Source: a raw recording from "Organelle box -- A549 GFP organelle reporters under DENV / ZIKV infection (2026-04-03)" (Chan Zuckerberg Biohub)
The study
Live A549 human lung adenocarcinoma cells, each well carrying one GFP-tagged organelle marker, were imaged in 3D every 6 hours on a spinning-disk confocal, in two uninfected wells, one Dengue-virus well and one Zika-virus well.

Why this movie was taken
It is one field of an uninfected control well (A6), one of 17 uninfected fields with this marker (wells A6 and B6), for comparison with 9 Dengue and 9 Zika fields. Nobody chose it for what it shows. Left panel: GFP-tagged MAP1LC3B, a marker for autophagosomes, as a maximum projection that may not span the whole cell depth, shown reduced in size with gamma 0.7; the brightest parts can saturate. Right panel: label-free phase of the same field, one plane. Only 4 frames, at 0, 6, 12 and 18 h after the first; 0.352 µm per pixel. Filming began a few hours after virus was added to the infected wells. Cells can move, divide or detach unseen between frames. Contrast is fixed; bleaching, drift and focus are not corrected. The archive's predicted nucleus and membrane channels are not shown.

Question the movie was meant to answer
Without virus, how do the MAP1LC3B signal and the cells' number, shape and position compare across the 18 h?

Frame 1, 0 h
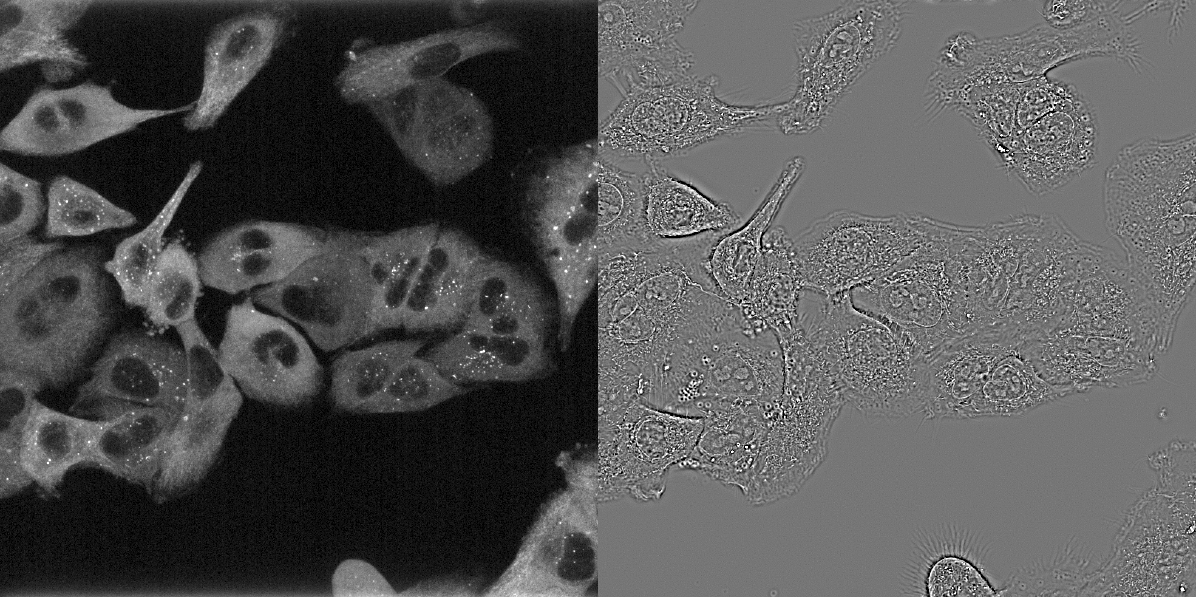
These A549 lung carcinoma cells carry GFP-tagged MAP1LC3B, which reports on autophagy, the pathway that wraps cytoplasmic material in membrane and delivers it to lysosomes. Much LC3B is soluble. When autophagy runs, the cell couples LC3B to phosphatidylethanolamine on growing autophagosomes, so diffuse signal condenses into puncta that later fuse with lysosomes. Dengue and Zika viruses are known to engage this pathway, so these uninfected cells set the baseline for LC3B and for cell number, shape and position.

At the start, most cells hold LC3B mainly as a diffuse cytoplasmic pool, weaker over the nuclei, with a modest and uneven set of puncta. Some cells have clusters beside the nucleus, where autophagosomes often gather near lysosomes; others show almost none. This fits basal autophagy, but puncta number cannot separate faster formation from slower clearance, and some puncta may be aggregates or lie outside the projected depth.

The cells are subconfluent, joined in flat islands with open substrate around them, and several extend long processes. Two elongated nuclei lie parallel across a shared boundary, probably in recently divided sisters. At the lower edge, a rounded cell with smooth LC3B signal is tethered by radiating retraction fibres, suggesting mitosis, although detachment could look similar.

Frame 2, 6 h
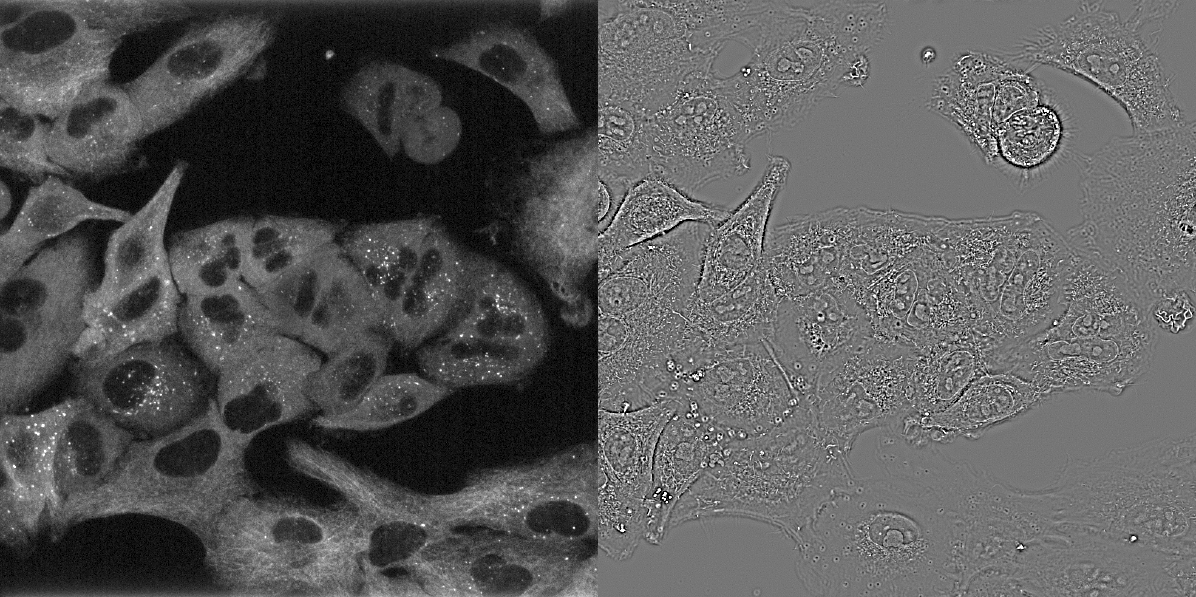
Over these six hours the uninfected cells spread and rearrange, and several raise their LC3B puncta load while others do not. In the central island, some cells with scattered puncta at 0 h now hold roughly twice as many, gathered around their nuclei, while neighbours are unchanged or stay mostly diffuse. Bright puncta per unit of cell area are unchanged across the field, so this is a cell-by-cell shift. More autophagosomes forming or slower lysosomal clearance could explain it, as could a shift in the depth projected.

Cells now cover about 71% of the field, up from 54%, and flat cells occupy substrate that was bare along the lower edge, probably by migration and spreading. The rounded cell there is gone, so it may have divided and re-spread. The flat cells' LC3B has a fibrous texture, perhaps soluble protein on microtubules, which LC3 is known to bind (PMC2843706). In the upper group, the elongated cell has separated, and one of the three clustered cells has rounded up on short retraction fibres. Its LC3B is nearly smooth, with only a few puncta and small irregular dark patches instead of a nuclear shadow, suggesting mitosis.

In a diffuse central-island cell, two nuclei lie where one large outline stood at 0 h, from a division or from nuclei that had overlapped. The paired, lobed nuclei persist, which weakens my recent-division reading; irregular or multiple nuclei are also possible.

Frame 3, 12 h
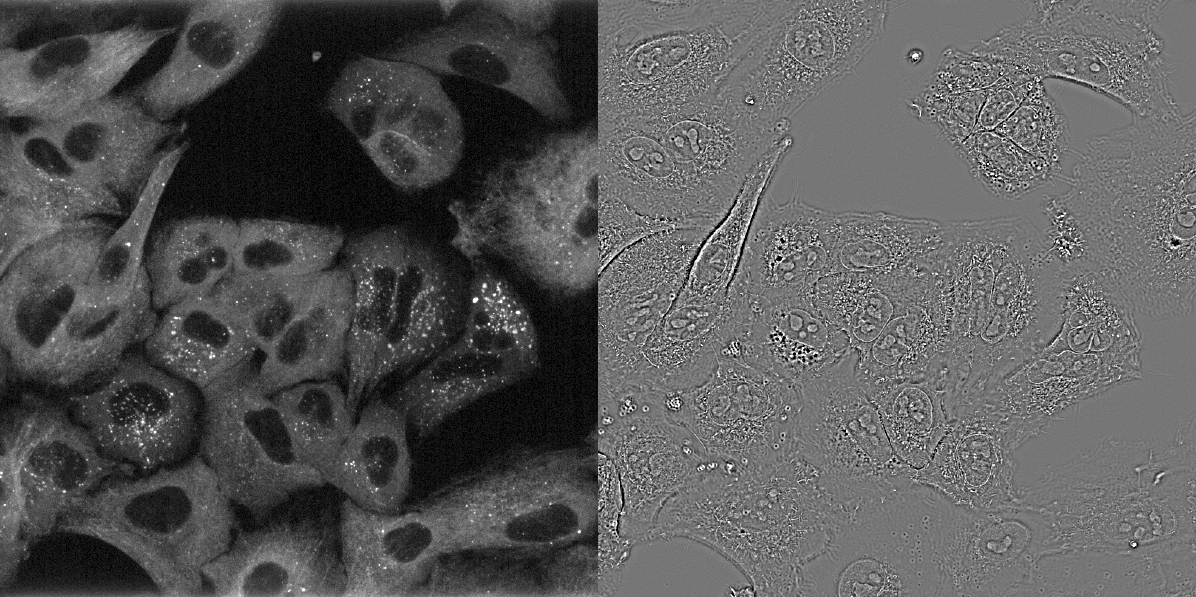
The uninfected cells keep rearranging and probably dividing, while basal autophagy stays uneven from cell to cell. In the upper group, three cells, one of them rounded at 6 h, are now four flat ones with sharp boundaries between four nuclei, and the elongated neighbour touches them again. A gain of exactly one cell strengthens the mitosis reading, although division itself fell between frames. The probable daughters hold only a modest number of LC3B puncta, and the densest puncta are in a neighbour that had stayed flat. Autophagosome formation is known to be repressed in mitosis and restored after division (PMC7138195), so it may be resuming in the daughters, but the neighbour's rise needs another cause.

In the central island, the cell with the perinuclear cluster keeps its dense puncta. A nearby cell's puncta have become brighter and more numerous, while the vesicles phase already showed there at 6 h have multiplied, perhaps lysosomes or lipid droplets. The island's right-hand cells have pulled in from open substrate, and the outermost holds larger, brighter puncta, while several neighbours remain mostly diffuse. Local accumulation of autophagosomes is likely, but faster formation, slower clearance or concentration by contraction could each explain it.

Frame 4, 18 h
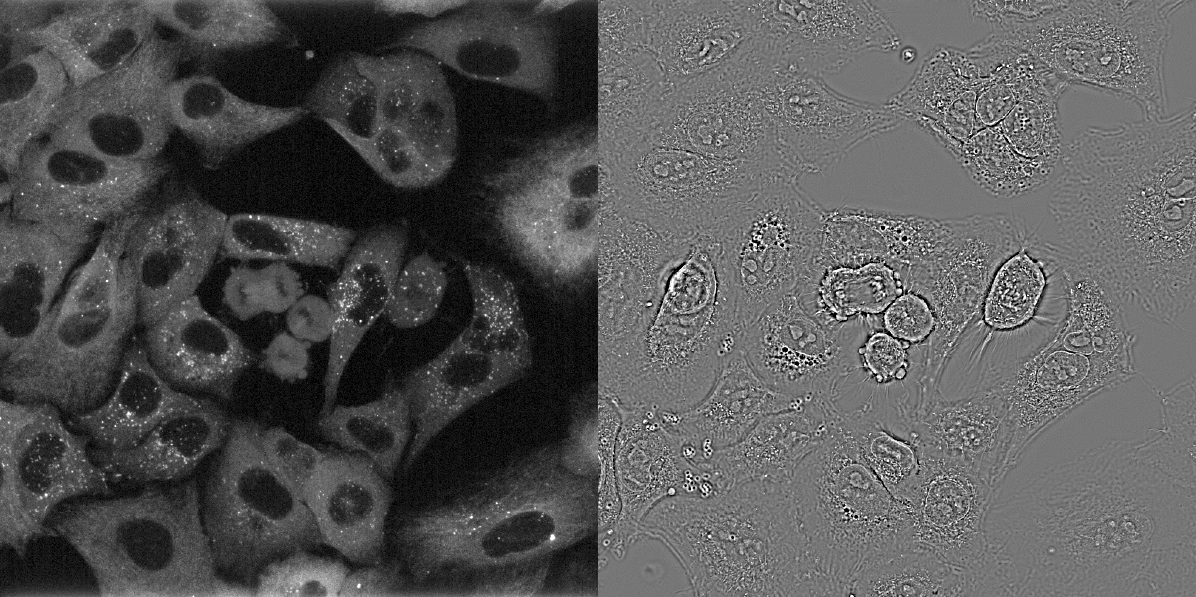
The uninfected cells are still proliferating, and here division is caught directly. In the central island, where two neighbours lay flat with intact nuclei at 12 h, one cell is now in late anaphase or early cytokinesis, with two separated chromatin bands excluding LC3B and a waist between them. Beside it, two small round cells with condensed chromatin are probably new sisters. No bright LC3B puncta remain in the three, where the flat pair had a modest number. This fits the repression of autophagosome synthesis at mitotic onset (PMC7138195), although rounding may lift puncta outside the projection.

The parallel-nucleus pair has probably resolved into a narrow, puncta-rich cell and a rounding one on retraction fibres, favouring two separate cells over one multinucleate cell. The rounding cell has fewer puncta than before but keeps some; if it is entering mitosis, these may be older autophagosomes, since LC3 puncta can last about 30 min (PMC7138195). A slender cell beside the island has lost its long process and rounded against a neighbour.

The outermost cell of the island loses its largest, brightest puncta and now holds many small ones, so that accumulation was temporary, unless focus changed. The flat cell above the dividing group has narrowed and gained puncta, with new phase vesicles. Two puncta-bearing cells with smaller nuclei lie where one had a dense perinuclear cluster, perhaps daughters that inherited autophagosomes. Basal LC3B remains strongly cell-specific without virus.

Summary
A549 cells keep LC3B mostly as a soluble cytoplasmic pool and lipidate some of it onto autophagosomes, seen here as puncta, which lysosomes then clear. Without virus, this basal autophagy stays uneven between cells and changes within hours. At 0 h most cells are diffuse with modest puncta. By 6 h several central-island cells hold denser perinuclear clusters, and by 12 h the cell at the island's right edge carries unusually large, bright puncta, which give way to many small ones by 18 h. Puncta-rich and nearly punctum-free cells lie side by side throughout.

Meanwhile the cells spread and proliferate. Flat cells occupy bare substrate along the lower edge by 6 h. In the upper group, one of three clustered cells rounds up at 6 h and four flat cells stand there at 12 h, so it probably divided. At 18 h one cell is in late anaphase or early cytokinesis beside two probable new sisters, all with smooth LC3B. Another cell rounds up on retraction fibres and keeps some puncta. No widespread cell death is evident.

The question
The movie answers this partly. The diffuse LC3B pool persists in all four frames, but its median falls by about 15% over 18 h, and by roughly a third in several central-island cells. Two other uninfected fields with this marker changed by -13% and +2%. Bleaching, thinning of spreading cells, movement across the edges and LC3B turnover cannot be separated. Bright puncta per unit of cell area stay nearly flat across the field, so the rise is confined to a subset of cells. By rough count of nuclei, including cells cut by the edge, visible cells rise from about 30 to the high thirties, through both division and movement across the field edges. Cells cover 54, 71, 76 and 74% of the field at 0, 6, 12 and 18 h, so most spreading comes early. Most cells stay flat, with some rounding, probably for mitosis, and others elongating or contracting, and islands rearrange. Six-hour gaps make many identities uncertain, and a partial projection and possible focus drift limit puncta comparisons. One field cannot define the uninfected range or measure autophagic flux.

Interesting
1. Three central-island cells develop prominent phase-visible vesicles, starting at 6 h in one and increasing through 12 and 18 h. The LC3B puncta of each also rise, but in one cell the vesicles multiply by 12 h while the puncta rise only by 18 h, and the two do not obviously coincide, so the vesicles are probably not simply autophagosomes. Lipid droplets, lysosomes or lamellar bodies are possible, and I am unsure which. The baseline matters because Dengue-induced autophagy is reported to deplete lipid droplets (PMC3185800). BODIPY, LysoTracker and electron microscopy would separate them.

2. At 18 h the anaphase cell adjoins probable newborn sisters. Adjacent mother cells may have divided nearly together because they were sisters themselves. A single large nuclear outline stood there at 0 h and two nuclei at 6 h, which would fit, but a second mitosis by 18 h would be fast for A549 cells, so two overlapping nuclei at 0 h are as likely. Filming every 10 minutes with lineage tracking would test it. Because LC3 puncta outlive their formation, an early marker such as ATG13 or WIPI2 (PMC7138195) would show at which mitotic stage autophagosome formation stops.

3. A cell with a perinuclear LC3B cluster at 6 and 12 h is replaced at 18 h by two puncta-bearing cells with smaller nuclei, which together hold about as many puncta, suggesting that daughters inherit autophagosomes or a high-autophagy state. Confidence is low to moderate. Tracking with a tandem mCherry-GFP-LC3B reporter, with and without bafilomycin, would distinguish inheritance, formation and slow clearance.

